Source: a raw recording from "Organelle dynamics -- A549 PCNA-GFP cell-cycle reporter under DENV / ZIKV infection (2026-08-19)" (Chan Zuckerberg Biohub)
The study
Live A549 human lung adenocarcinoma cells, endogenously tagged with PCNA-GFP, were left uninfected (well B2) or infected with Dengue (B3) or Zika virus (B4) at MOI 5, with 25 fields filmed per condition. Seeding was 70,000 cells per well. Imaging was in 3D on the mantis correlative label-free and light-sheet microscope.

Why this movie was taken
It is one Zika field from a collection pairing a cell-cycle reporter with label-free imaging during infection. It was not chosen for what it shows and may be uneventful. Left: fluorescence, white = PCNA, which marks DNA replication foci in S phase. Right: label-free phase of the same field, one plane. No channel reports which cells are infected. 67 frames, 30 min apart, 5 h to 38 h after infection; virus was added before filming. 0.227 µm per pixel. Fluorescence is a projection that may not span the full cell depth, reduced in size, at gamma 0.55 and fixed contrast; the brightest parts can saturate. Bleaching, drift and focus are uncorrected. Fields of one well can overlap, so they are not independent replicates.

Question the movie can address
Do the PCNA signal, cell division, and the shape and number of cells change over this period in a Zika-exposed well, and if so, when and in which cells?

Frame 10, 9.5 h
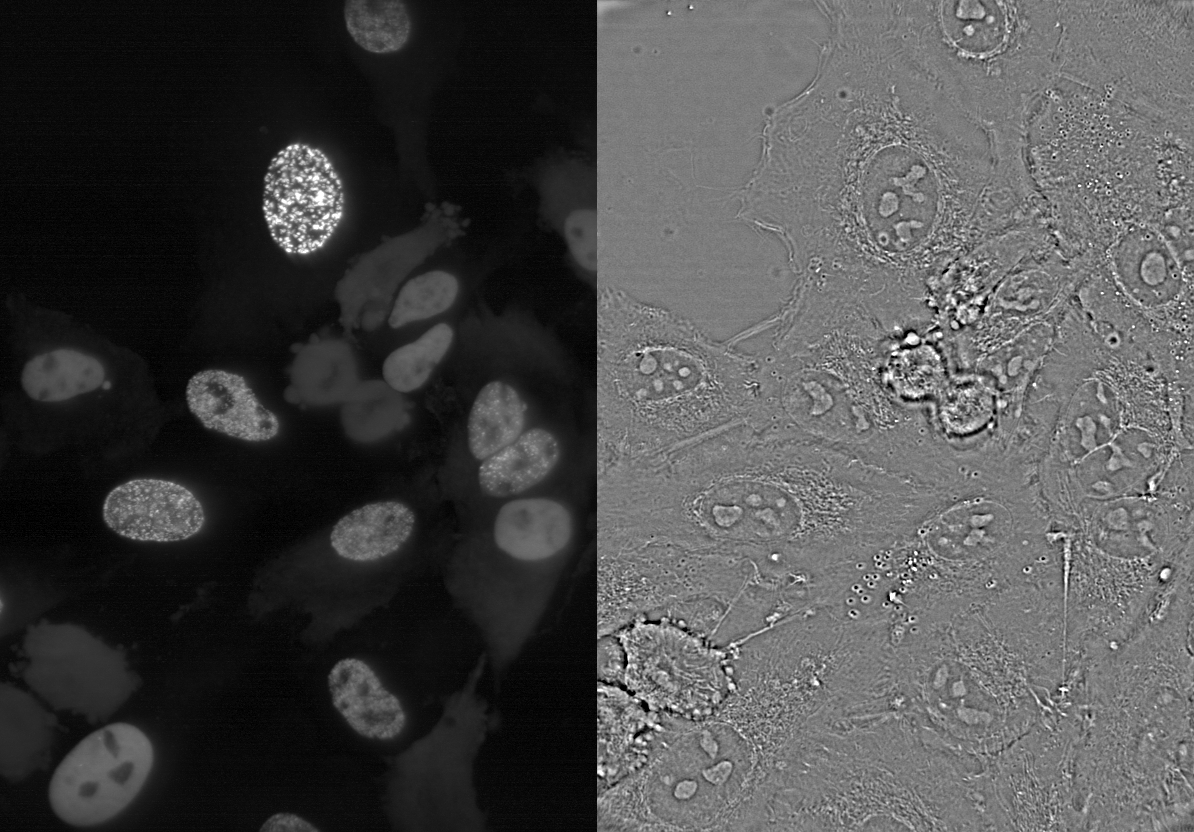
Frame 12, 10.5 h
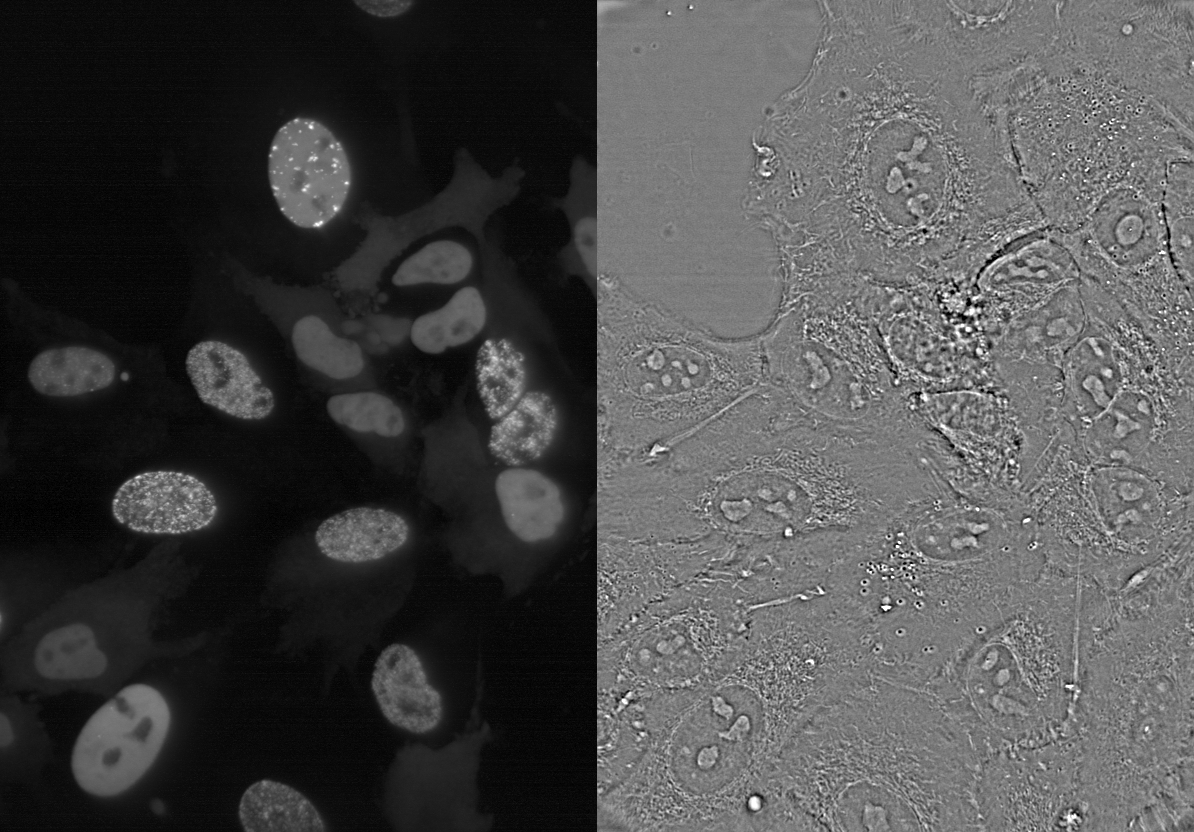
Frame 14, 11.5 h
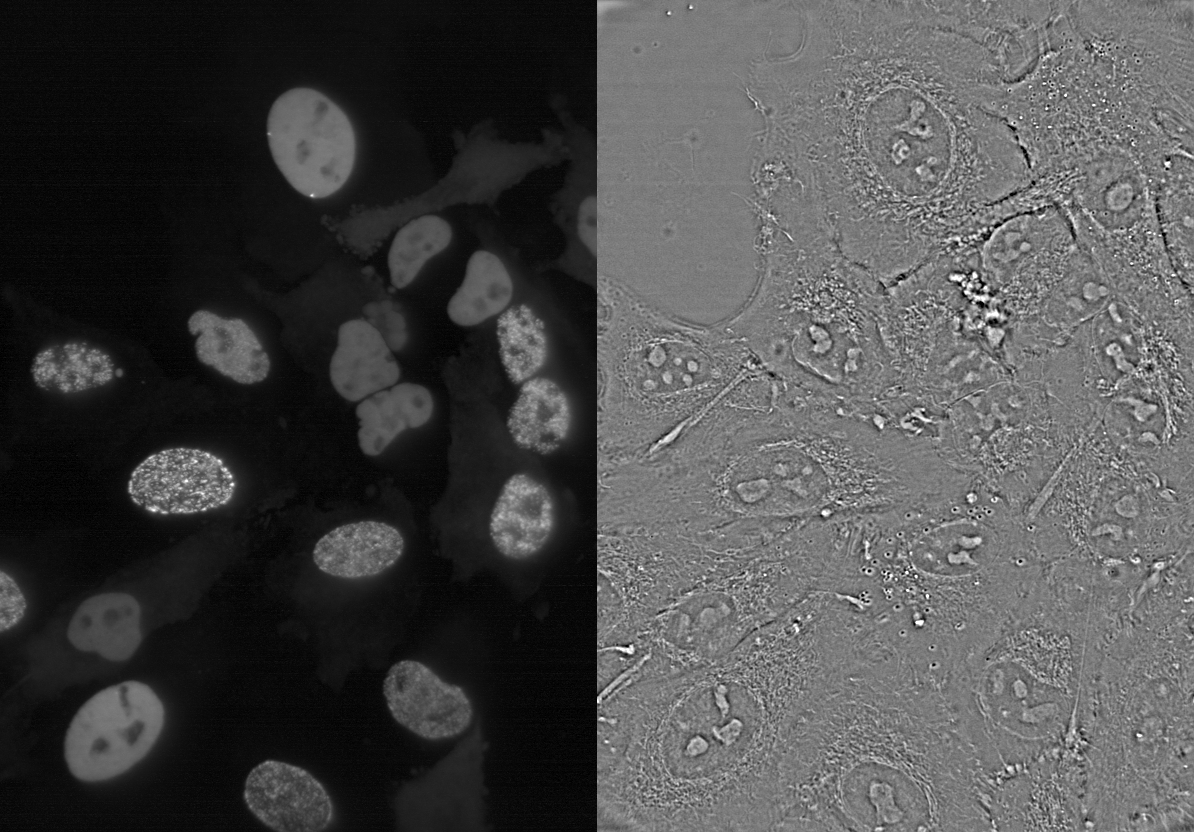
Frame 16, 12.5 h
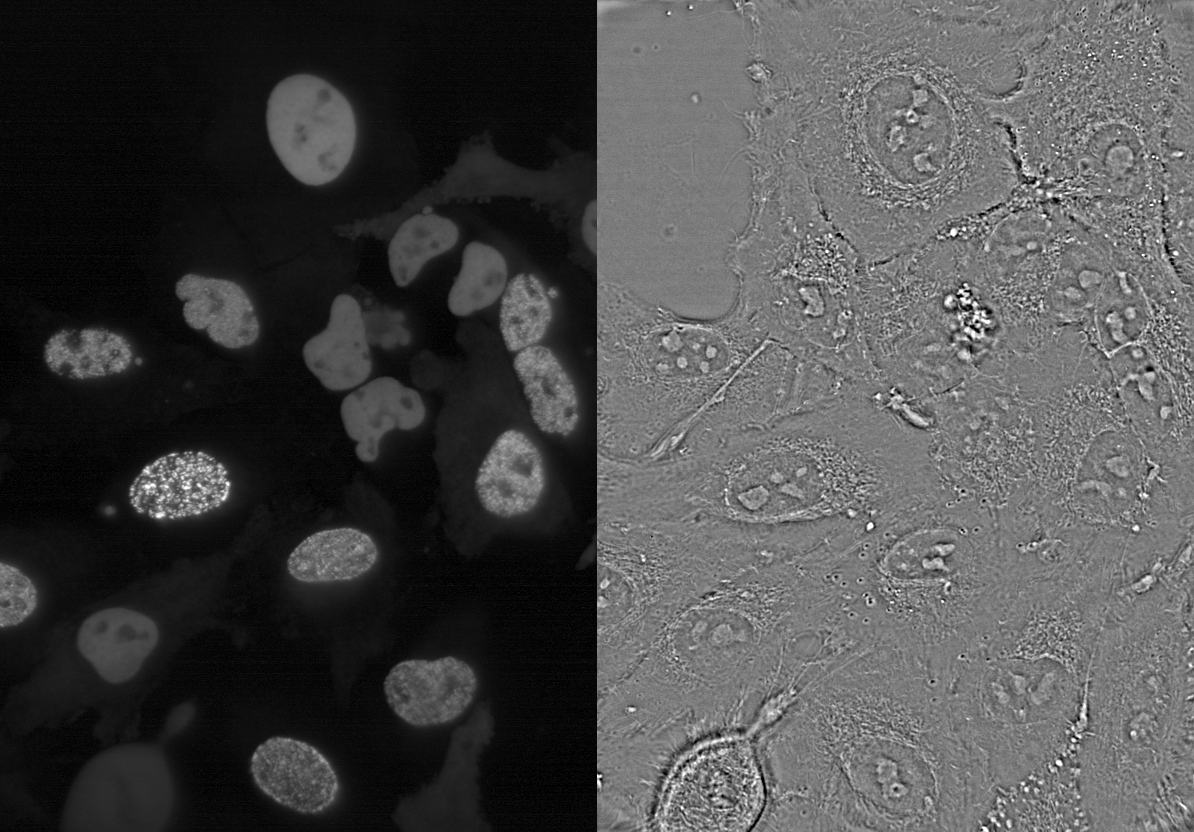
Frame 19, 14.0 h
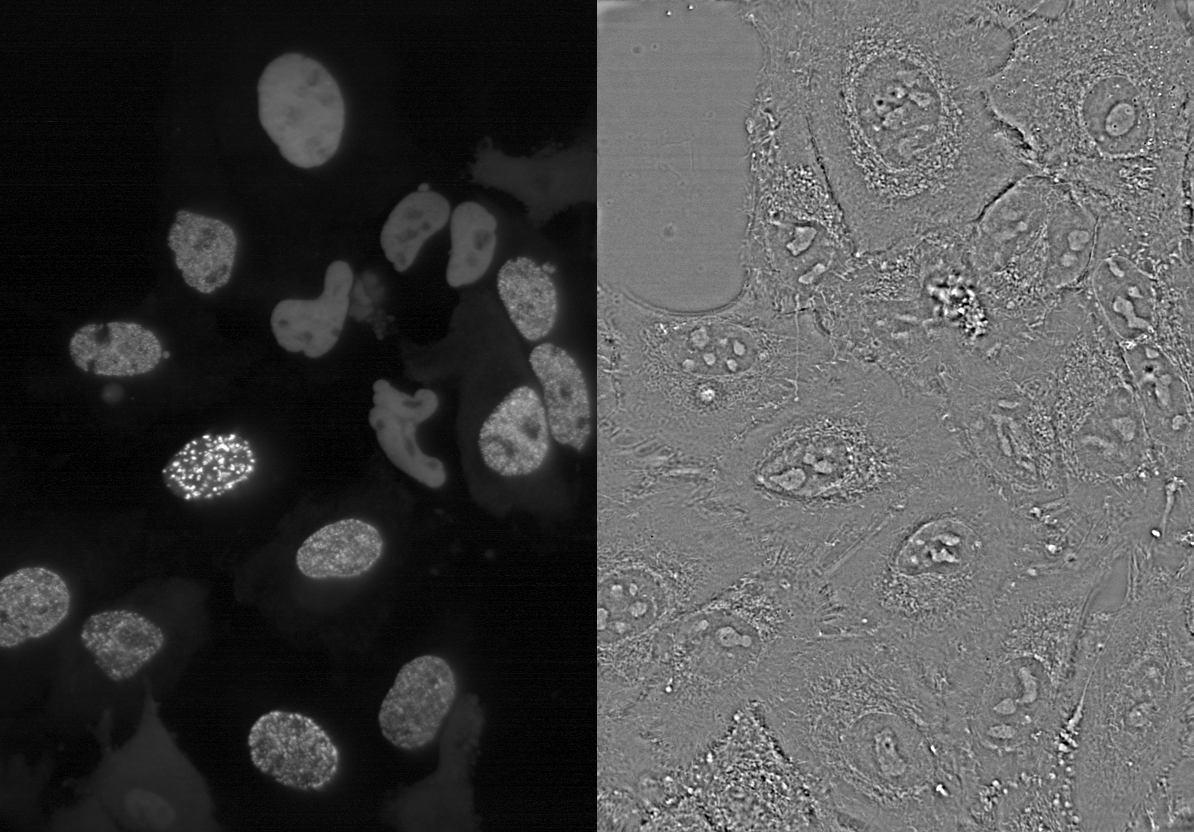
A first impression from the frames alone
Daughters born later keep PCNA in the cytoplasm for hours instead of clearing it into the nucleus. Seen: after the 9.5 h division the cytoplasm is nearly dark by 11.5-12.5 h. The top pair (born about 15 h) and central pair (about 19 h) still show clear PCNA-filled cytoplasm around dim nuclei 5-8 h later, until some die. Inference: nuclear import, envelope rebuilding or PCNA retention may weaken as time after exposure increases. The failed 33 h division, with PCNA still cytoplasmic hours later, could be the extreme case. Established: flavivirus proteins interact with importins and can damage nuclear pores in other cells. Cell spreading, low G1 PCNA and cell-to-cell variation are alternatives.

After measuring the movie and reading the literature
Late-born daughters keep PCNA outside the nucleus
In this Zika-exposed field, most daughter cells born after 12 h kept more of a DNA-replication protein outside the nucleus than the three early families did, but a good number of uninfected families looked the same, so the film cannot say whether the virus is the cause.

What could not be tested comes first. No channel shows which cells are infected, nothing reports nuclear import or the envelope, and each condition is one well. Cause and mechanism are therefore untested.

What is seen: when a cell divides, PCNA floods the cell and each daughter must gather it back into a new nucleus. In the main movie, 3 of 3 families born at 8.5-9.5 h had cytoplasm/nucleus ratios of 0.05-0.11 at 3-5 h after cleavage, and 6 of 6 families born at 13-26.5 h had 0.20-0.45. The first reader's contrast is real. It is a step followed by a decline, not a progressive rise (rho +0.42, p=0.26). Late nuclei still fill, slowly: in the top pair the ratio falls and nuclear signal rises.

Is it due to the virus? The evidence divides. Against: 7 of 16 uninfected families, in all three uninfected movies, reach 0.29 or more. For births after 12 h the count is 6 of 9 Zika and 5 of 13 uninfected families (p=0.125). For births after 21 h the groups do not differ, though with only two Zika families. One slow uninfected daughter came from a mother with almost no cytoplasmic PCNA, so a bright mother is not required. The early Zika families were unusually fast, which exaggerates the step.

In favour: among births at 12-21 h, 5 of 7 Zika but 0 of 5 uninfected families reach 0.29 (p=0.030; p=0.010 at 5-8 h). Four of the five matching late uninfected families come from one crowded field; without it, late Zika families are higher (p=0.023). Yet without the main movie the 12-21 h difference fades with the median ring (p=0.39) and survives only with the brighter ring (p=0.036). These windows and exclusions were chosen after seeing the data.

A general collapse of the nuclear barrier was not seen: early-born daughters mostly kept ratios of 0.02-0.11 to 21.5-26 h, and three late mothers held PCNA in their nuclei just before dividing.

Could the image processing have made it? The dark and filled cytoplasms are plain by eye, so not wholly. But the projection hides cell thickness, neighbours leak into the ring, and ring choice changes the p values. This could produce part of the group difference.

Nearest paper opened: PMC7354628, nucleoporin damage by Zika in Huh-7 cells; it does not follow PCNA or daughters. Low nuclear PCNA for 8-10 h after mitosis is normal (PMC5464964). No report of slow PCNA accumulation in flavivirus-exposed daughters was found. I favour normal variation (60%), with a viral effect open at about one in five.

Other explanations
1) Zika exposure slows post-mitotic accumulation of PCNA in nuclei (import, pore or envelope rebuilding, or G1 retention). About 22%. For: the 12-21 h difference above; curved nuclei in E around a dark perinuclear zone that could be a replication compartment (inferred). Against: uninfected families as high; no excess at 21-32 h (only 2 Zika families); no infection marker. Mechanism untested.

2) Less PCNA made, or a stressed quiescent-like G1 with dim nuclei. About 10%. For: low N goes with high C/N (Zika rho -0.56, p=0.046; uninfected -0.44, p=0.09), partly built in because N is the denominator. Against: absolute C is also higher in E and F than in A and B.

3) Geometry or display as sole cause: thicker late cells, neighbour light in the ring, black-point clipping. About 8%. For: projection and crowding do change values (median and 70th-percentile rings differ). Against: dark cytoplasm in A and B and filled cytoplasm in spread cell pair E are plain by eye.

4) Loss of the nuclear barrier in every exposed cell. Not seen: 5 of 5 early-born daughters tracked (A1, A2, B1, B2, C) kept C/N mostly 0.02-0.11 to 21.5-26 h, and 3 of 3 late mothers measured in good focus (E, G, H) were at 0.04-0.11 before division. Exceptions: C 0.20 at 14.5 h in S phase and 0.20 at 26 h; B1 0.64 at 26 h, where the point was off the nucleus (N 6).

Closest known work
Nearest: PMC7354628 (opened by passages). Dengue and Zika NS2B3 protease damages nucleoporins in Huh-7 cells; TPR, Nup153 and Nup98 fall at 24 h of Zika infection; kidney-shaped nuclei are mentioned. Same: a possible transport mechanism and time scale. Differs: fixed hepatoma cells, no PCNA, no daughters followed. Left as new, if real: slower PCNA accumulation after division in Zika-exposed live cells.

PMC5464964 (opened by passages): endogenous mRuby-PCNA; nuclear level is low for 8-10 h after mitosis and falls on cell-cycle exit; PCNA goes to the cytoplasm at envelope breakdown. Same: explains dim post-mitotic nuclei. Differs: no virus; C/N after division not reported in the passages read.

PMC5180086 (opened by passages): abnormal mitosis and death of progeny in Zika-infected neural progenitors. Differs: no PCNA partition in the passages read.

PMC11311332 (opened): replication protein levels through the cycle; my search words gave no match.

PMC10778312 (importin targeting) and PMC5069676 (cytoplasmic PCNA by export in leukaemia): abstracts only.

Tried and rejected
Automatic segmentation and linking split S-phase nuclei and missed dim daughters, so points were hand-placed. A 70th-percentile ring is more exposed to neighbours; the median ring is the main measure and both are reported. W1b frame 17 (off target) was dropped. The mother F point was misplaced (N 24) and not used. A monotonic rise of C/N with birth time was tested and not found. Leave-one-field-out was run and weakened both readings. Dengue: two divisions only, not compared. Not possible here: infection status, NLS import assay, envelope markers, cell thickness.

